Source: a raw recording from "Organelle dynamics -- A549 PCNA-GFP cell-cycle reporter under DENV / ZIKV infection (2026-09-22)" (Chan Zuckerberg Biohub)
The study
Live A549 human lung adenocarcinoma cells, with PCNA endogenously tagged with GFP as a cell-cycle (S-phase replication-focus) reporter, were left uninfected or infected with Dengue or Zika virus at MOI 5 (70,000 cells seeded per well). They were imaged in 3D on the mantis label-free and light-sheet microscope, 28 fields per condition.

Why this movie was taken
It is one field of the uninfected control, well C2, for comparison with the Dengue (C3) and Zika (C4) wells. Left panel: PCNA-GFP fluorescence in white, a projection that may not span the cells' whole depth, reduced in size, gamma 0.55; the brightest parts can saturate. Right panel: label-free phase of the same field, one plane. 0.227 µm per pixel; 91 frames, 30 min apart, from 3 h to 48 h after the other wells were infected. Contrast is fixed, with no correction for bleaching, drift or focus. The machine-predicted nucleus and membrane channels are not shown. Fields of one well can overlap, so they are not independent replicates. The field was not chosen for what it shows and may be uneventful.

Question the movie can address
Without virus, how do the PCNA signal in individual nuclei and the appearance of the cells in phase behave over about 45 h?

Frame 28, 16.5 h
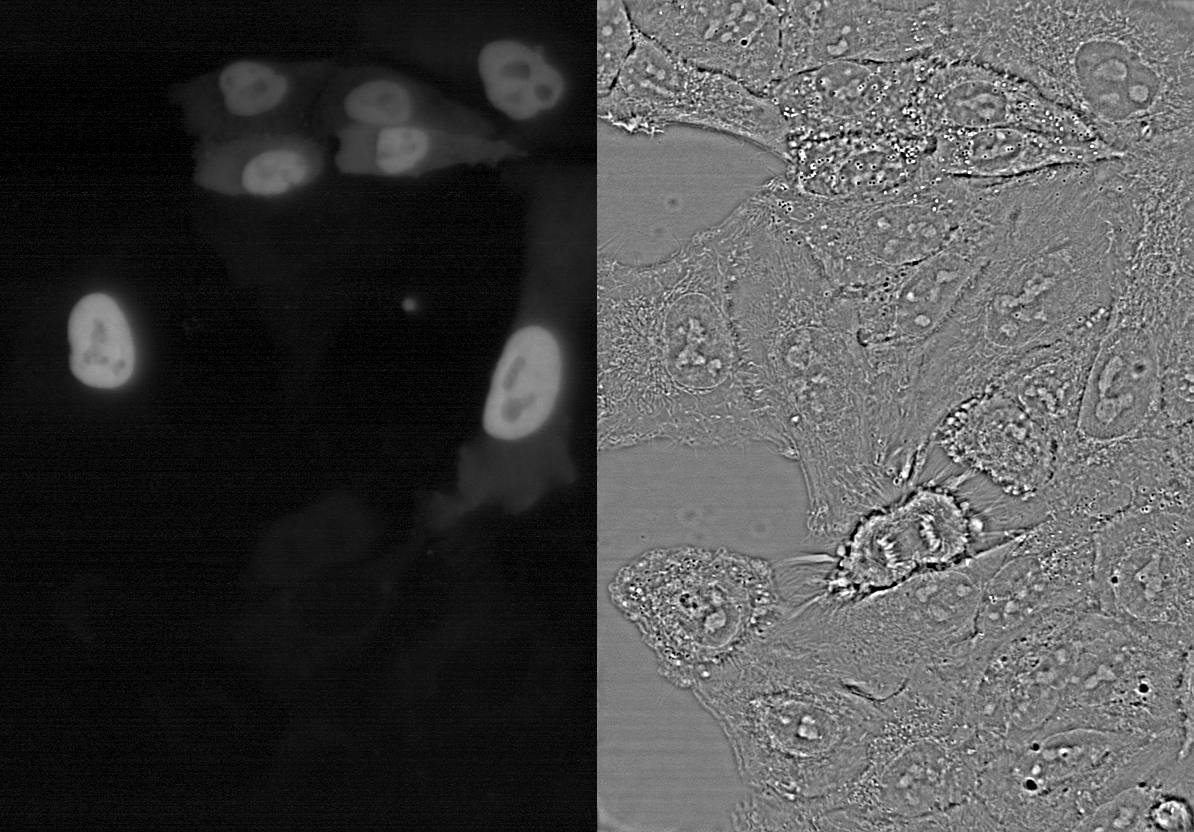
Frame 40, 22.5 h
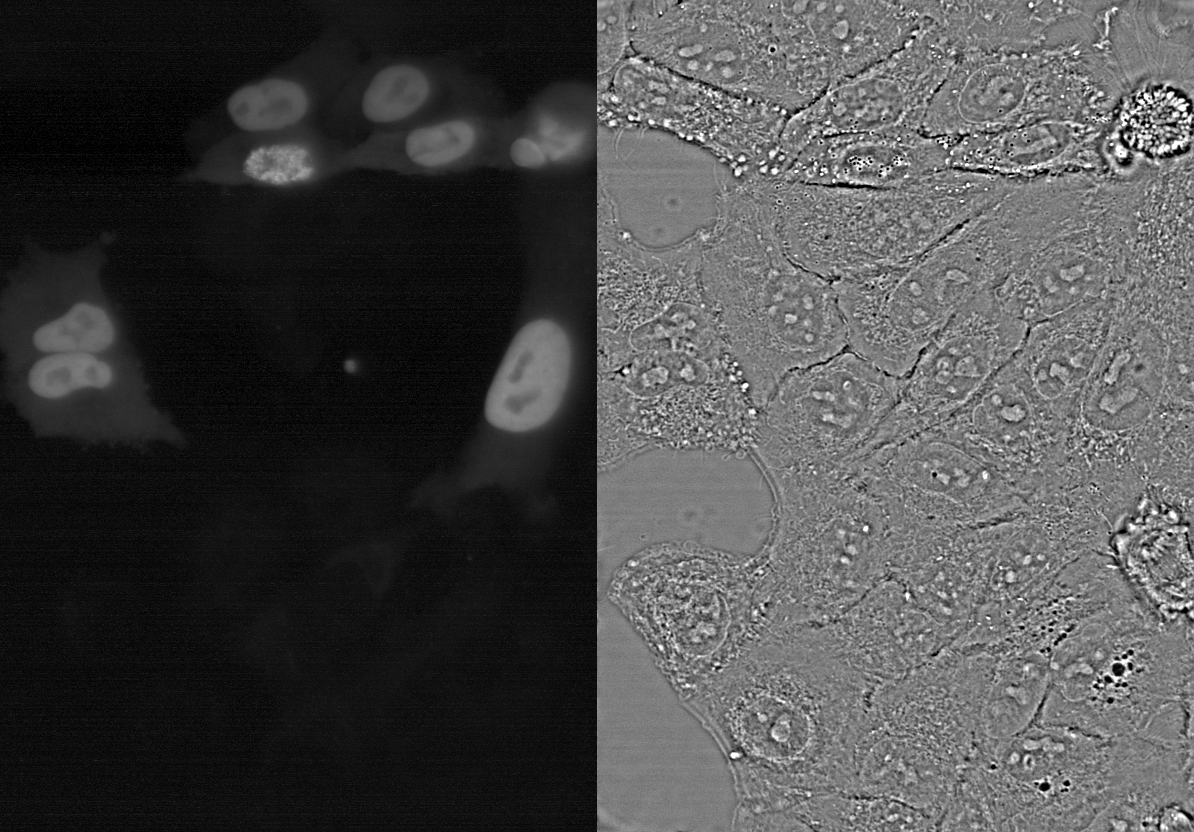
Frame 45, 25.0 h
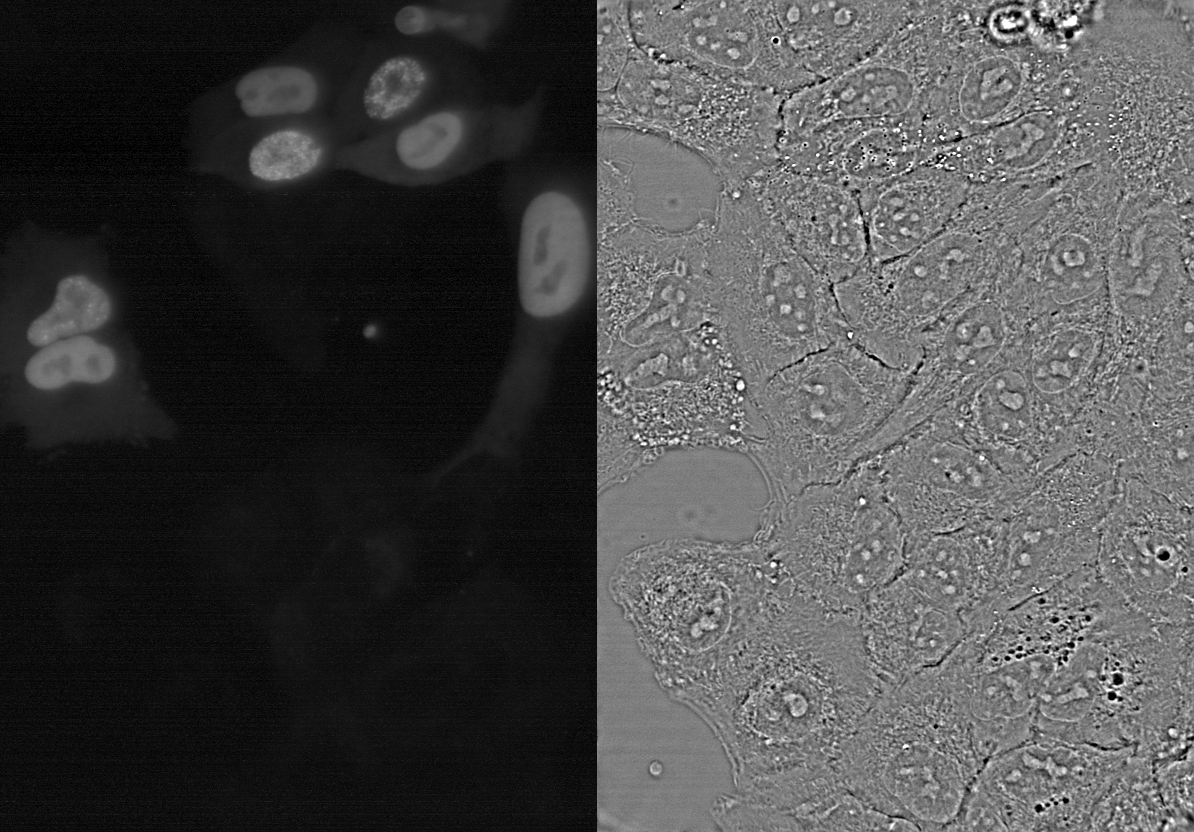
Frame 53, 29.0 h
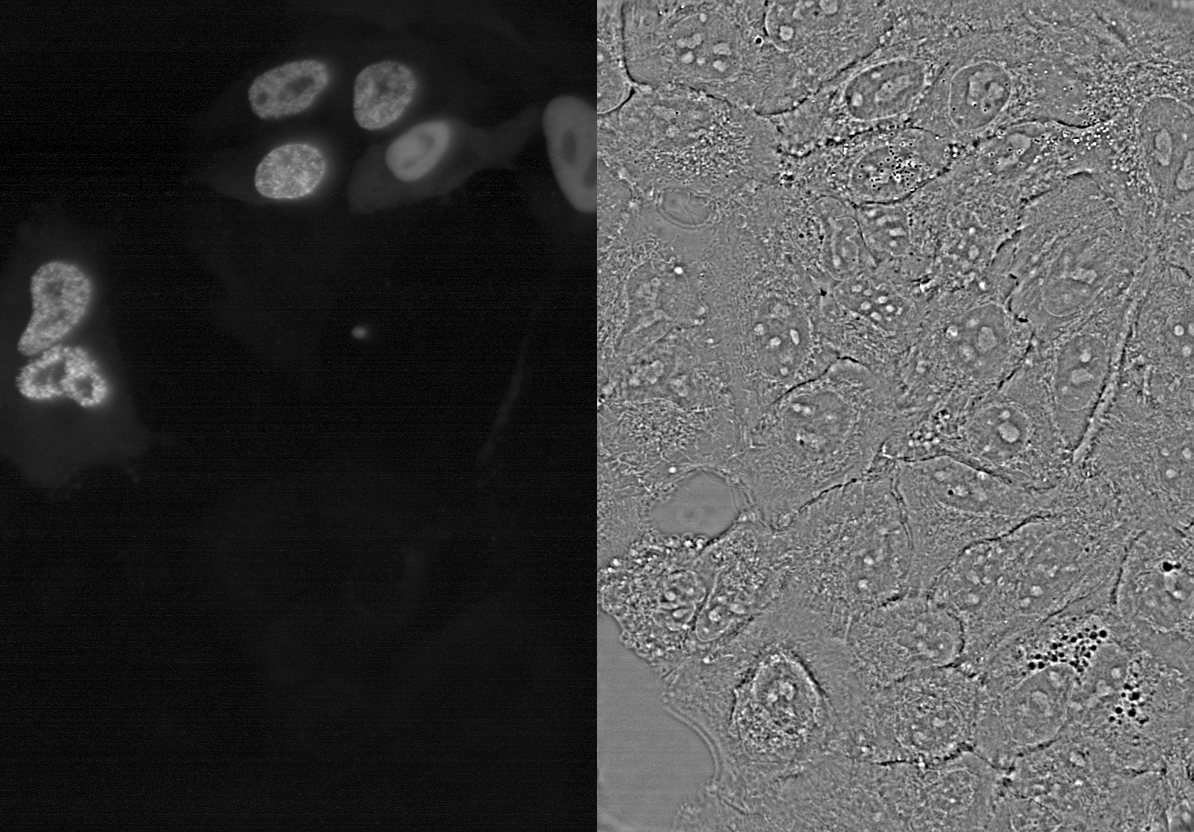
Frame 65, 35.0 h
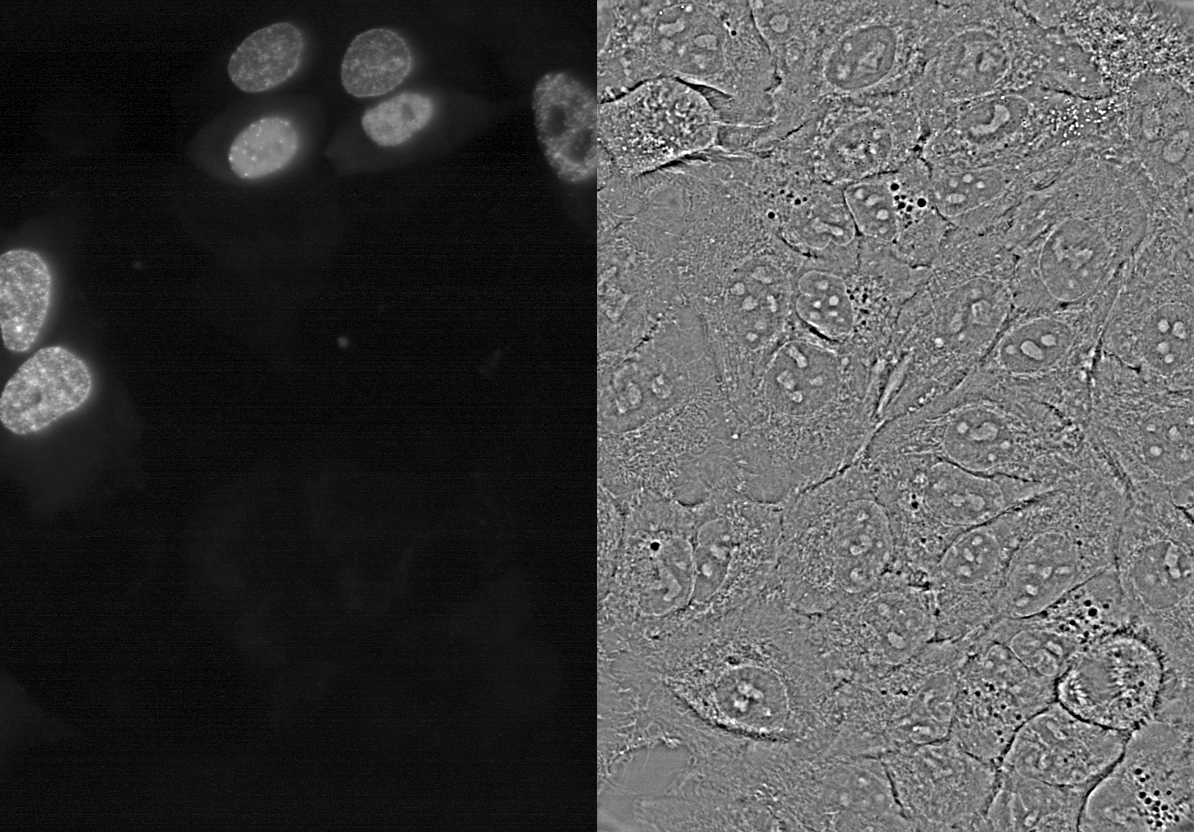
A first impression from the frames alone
The large non-replicating cell migrates into the site of a dying neighbour soon after the death. Seen: the large nucleus stays in nearly one place from 3.0 to 22.5 h. The labelled cell above it balls up at 22.0 h, and its refractile body moves off by 25 to 26 h. From about 23.5 h the large nucleus moves toward that site and is close to it by 27 to 28.5 h. Its cell trails a long PCNA-filled tail, part of which seems isolated at 30 to 31 h. Known: epithelial neighbours often move or spread into space vacated by a dying or extruded cell. Inference: the death released or attracted this cell. The notes describe the death and the migration separately, but their timing and direction fit one local response. It is one case, so coincidence is possible.

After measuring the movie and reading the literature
Neighbour moves into space left by dying cell
In one case, a large cell that had wandered without getting anywhere for 19 hours moved about 50 µm toward the spot left by a dying neighbour, starting about an hour after that neighbour balled up, but whether the death caused the move is untested.

What could not be shown comes first. The causal claim needs other deaths followed by directed movement. The four other control fields gave no scorable death. In one Zika field none of 13 pairs of refractile body and labelled neighbour showed a large approach (maximum 6.1 µm in 4 h); those bodies were found automatically and infection may alter motility. The claim rests on one death and one cell.

The described event itself is real. In this uninfected field a PCNA-labelled cell rounds at 22.0 h, its nucleus condenses into fragments, and the refractile body leaves through the top. Below it lies a cell with a large, smooth nucleus. After stage correction that nucleus wandered within about 14 µm for 19 h with no net vertical velocity (0.09 ± 3.0 µm/h), at times moving away from its neighbour. At 23.0-23.5 h it began to rise, peaked at about 19 µm/h, and stopped at about 27.5 h after some 52 µm, beside the place where the fragmenting nucleus had been but about 21 µm from where that nucleus lay before death. Its rear drew into a thin tail that left a remnant. The nucleus is visible in phase too, so the projection did not create the move.

Its 48 µm in 4 h is the largest of 107 track segments in five control fields of one well, ahead of two newly divided daughters. The Zika field holds one larger, unchecked value of 58.3 µm. Of six well-tracked nuclei near the event only this one moved far; two others drifted 6-7 µm the same way. Stage drift or sheet flow cannot explain the move.

Several measurements weaken the link. The cell was already stretched toward the doomed neighbour, and its rear edge had been retracting since about 8 h. One earlier step toward the site reached 7.8 µm/h, matching the first phase of the later move. A cell just below-right rounded for division in the same frame as the death. I put death as enabling the move at about 50%, coincident rear release at 30% and the mitosis at 17%.

The large cell is not permanently non-replicating: PCNA foci appear from 34.5-35 h. Whether that has anything to do with the move is untested.

The record has no paper and mentions none of this. Neighbours crawling toward apoptotic cells, especially at low packing density, are described in MDCK (PMC7810754). What remains is a large, delayed single example in A549. A count of deaths across the 28 control fields, scoring prior front position and nearby divisions, would decide it.

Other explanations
1. Coincidental rear release of an already polarised cell (about 30%). For: early front extension and slow rear retraction; 0 of 13 Zika pairs. Against: nucleus made no net progress until after the death and stopped beside the site.
2. Push or contact change from a mitosis just below-right, rounding at frame 39 and dividing at 40-42 (about 17%). For: same frame as the death; daughters re-spread behind the cell as it leaves. Against: mitoses are common here without such a move nearby (visual impression, not counted). Cannot be excluded.
3. Group flow or stage drift (<3%): neighbours move at most about 7 µm.
4. Wrong nucleus linked (<1%): nucleoli and position are continuous in both channels.
5. Projection or excerpting (<1% for the movement): the nucleus is seen in the same places in single-plane phase, all 91 frames were used, and nothing is averaged. The brightness drop could be a projection-depth or illumination effect. The field edge hides neighbours to the right and part of the cell's front, and cells outside the field could matter.

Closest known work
Nearest opened: PMC7810754 (passages). In MDCK monolayers neighbours of apoptotic cells extend lamellipodia and move edges toward the extrusion site, in laser-induced and natural deaths; it states that at low packing density neighbours crawl toward the site with little purse-string. Same: directed neighbour movement to a dying cell. Differs: MDCK, basal edges during extrusion, not an about 50 µm whole-nucleus move of one A549 cell starting an hour later. What is left as new: only the size and delay of this single example.
Search abstracts only, not opened: PMC9499537 and PMC11308913 (apoptosis-induced ERK waves), PMC2927909 (contact inhibition of locomotion), PMC8789724 (mechanical communication after apoptosis).

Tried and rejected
Whole-field block matching was noisy, with frequent false matches, so individual nuclei were tracked; phase tracking of the large nucleus fails after frame 44, so its fluorescence track was used. n5, n6 and the lower labelled-cell phase tracks were not relied on. A fixed image seam at y about 168 was suspected from the sharp cytoplasm edge; the row test was not conclusive. A low-threshold body detector picked up normal texture and was tightened, but still detects lipid-like granule clusters. Stage registration failed at the steps after frames 78 and 79, set to zero, outside the event. The stage correction is itself estimated from the moving tissue; the raw track shows the same move.

